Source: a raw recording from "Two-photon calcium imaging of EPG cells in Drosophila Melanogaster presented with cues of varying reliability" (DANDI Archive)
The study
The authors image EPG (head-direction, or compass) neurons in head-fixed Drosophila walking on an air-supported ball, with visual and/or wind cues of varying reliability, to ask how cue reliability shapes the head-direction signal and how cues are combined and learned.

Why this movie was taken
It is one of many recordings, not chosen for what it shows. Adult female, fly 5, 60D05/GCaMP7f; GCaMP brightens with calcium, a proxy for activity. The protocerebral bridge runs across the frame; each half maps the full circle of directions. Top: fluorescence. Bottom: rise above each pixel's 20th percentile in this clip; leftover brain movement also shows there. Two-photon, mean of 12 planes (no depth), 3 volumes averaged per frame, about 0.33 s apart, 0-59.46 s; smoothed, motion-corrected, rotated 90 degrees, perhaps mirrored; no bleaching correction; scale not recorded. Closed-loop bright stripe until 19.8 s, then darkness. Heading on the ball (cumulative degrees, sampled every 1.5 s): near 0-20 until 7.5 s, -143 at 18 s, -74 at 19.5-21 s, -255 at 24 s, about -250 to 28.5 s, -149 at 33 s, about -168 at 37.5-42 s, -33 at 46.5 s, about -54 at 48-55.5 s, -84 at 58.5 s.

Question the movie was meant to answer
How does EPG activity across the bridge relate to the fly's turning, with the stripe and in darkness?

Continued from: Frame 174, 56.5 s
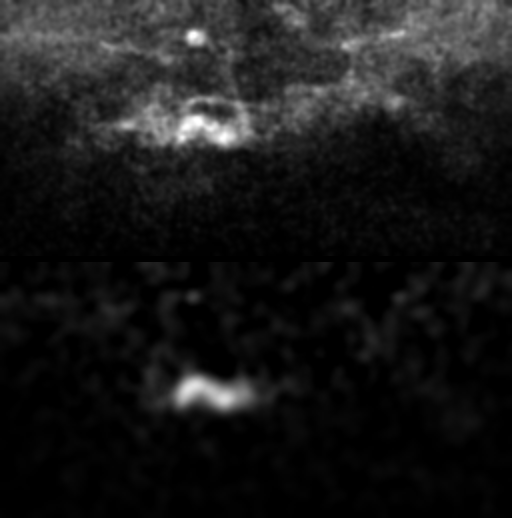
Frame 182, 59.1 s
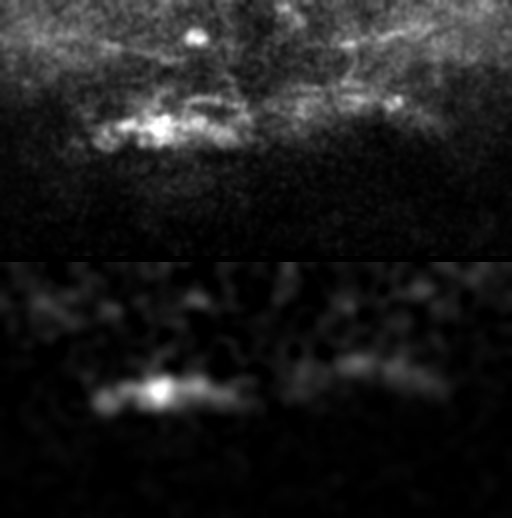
The compass bump weakens and edges toward the midline, then shifts quickly in the positive-heading direction and strengthens, without a stripe. In the initially weaker half, medial EPG activity declines through 57.8 s, when a faint spread into the other half's medial glomeruli appears, mostly retracting by 58.2 s. At 58.5 s the glomerulus nearest the midline leads and that spread returns more strongly. The middle glomerulus then matches or exceeds the medial ones at 58.8 s and dominates by 59.1 s, with a medial trail and a faint rise at the lateral end. The other half's middle-to-lateral partner reappears, as expected for one bump moving on the ring.

The first small step fits the turn from -65 degrees at 57.0 s to -84 at 58.5 s: the compass is following direction again, though displaced by more than 100 degrees. PEN drive for a positive turn is probably recruiting the new wedges, while slow calcium decay leaves the trail. Heading gives no sign of such a turn by 58.5 s, so this could be a late counter-turn or a network shift. The peak now resembles that near -74 degrees under the stripe; with no later heading sample, that match could be coincidental. Neighbouring processes also sharpen slightly; focus may add to the faint rises but not explain the relocation.

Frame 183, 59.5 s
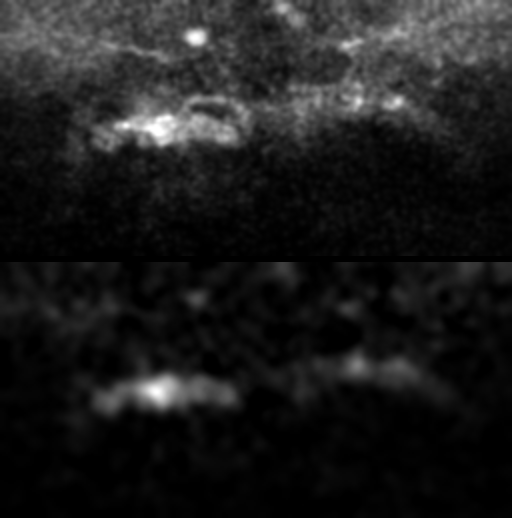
The compass bump holds its new place and stops strengthening. EPG activity still peaks in the middle glomerulus of the initially weaker half, slightly dimmer than at 59.1 s, with lingering medial activity, while the other half's middle-to-lateral partner persists. Two consecutive frames with the same paired pattern make the positive-direction shift more credible than a one-frame flicker. PEN drive has probably eased, leaving recurrent excitation to hold the bump; a third of a second is too short to tell whether the medial signal is slow indicator decay or continued firing.

Across the clip, both copies usually moved together. Under the stripe the bump's place followed heading, apart from the excursion at 1-3.5 s. In darkness it kept following for over 20 s, apart from an overshoot at about 30.5-33.5 s, then lost its match during the turn at 43-46.5 s and stayed more than 100 degrees off until at least 58.5 s, whenever it was bright enough to read.

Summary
EPG neurons hold the fly's heading as one activity bump on a ring, displayed once in each half of the bridge. From other work, recurrent excitation and inhibition sustain the bump, PEN neurons shift it with turns, and visual input anchors it. Under the stripe, the bump made an excursion of about 80-100 degrees and returned (0.7-3.9 s) although heading stayed near 0-10. It then travelled along the bridge in steps (8.5-17 s) as the fly turned to -143 degrees, and reversed by 19.3-19.6 s, near -74 degrees. In darkness (from 19.8 s) it followed the turn to -255 degrees, crossing the midline by 23-24.5 s. It swung back at 28.4-33 s, overshooting by 60-70 degrees, and agreed with heading again by 34.5 s. It nearly vanished around 38.6-40.5 s and was at or near baseline for most of 50-55 s, reappearing near its last clear place each time. During the turn from -169 to -33 degrees (42-46.5 s) it moved late and then backward, ending more than 100 degrees off. PEN drive and recurrent memory are inferred, since only EPG calcium was imaged.

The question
EPG activity moves along both bridge halves together, in opposite directions for opposite turns, and its place usually follows heading. With the stripe, after the early excursion, the typical mismatch is about 20 degrees and the bump moves about as far as the fly turns. In darkness the match is about as good for the first 24 s, including 24-28.5 s near -250 and 34.5-36 s near -170, apart from the overshoot near 33 s. It then fails: offsets are about -124 degrees at 46.5-48 s and -115 to -145 at 57-58.5 s. Bump and heading align best within about 0.7 s of each other, so misaligned records do not explain the failures. Flies in other work also track heading in darkness with some drift and larger slow shifts (PMC5440168). Heading every 1.5 s is too sparse for exact lag or gain. One fly and one fixed stripe-then-dark order cannot isolate the stripe's effect.

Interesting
1. In darkness the bump fades when heading is steady, then reignites in nearly the same place (38.6-42.8 s, 49.0-56.5 s), the second time keeping its wrong offset. Bump strength follows turning speed in darkness (correlation about 0.6). Two other flies of the dataset also dim at steady heading, one in darkness and under a dim stripe, one under a bright stripe where the bump stays visible, so darkness is not the only cause. Dopamine from ExR2 neurons links EPG amplitude to rotational speed (PMC9729112). Hidden memory in weak EPG firing or partner cells is moderately likely; small focus changes may contribute. Test with walking speed at full rate, EPG electrophysiology, a calcium-independent reference dye and brief silencing during the quiet period.

2. The bump leaves heading at sampled moments: 1.5-3.0 s with the stripe, 31.5-33.0 s and from 46.5 s in darkness. Missed turns between samples cannot explain these, so PEN-driven or network errors are likelier. The first two recovered, one with a stripe and one without; the last persisted through the last heading sample. Test by imaging PEN and EPG together with full-rate heading.

3. The stronger half changes with bump position. Peak rise relative to baseline is similar in most glomeruli (about 1-2 fold) although absolute rise varies several-fold, so labelling or imaging depth explains most of it rather than asymmetric drive. Test with a co-expressed structural fluorophore, repeated full rotations and more flies.

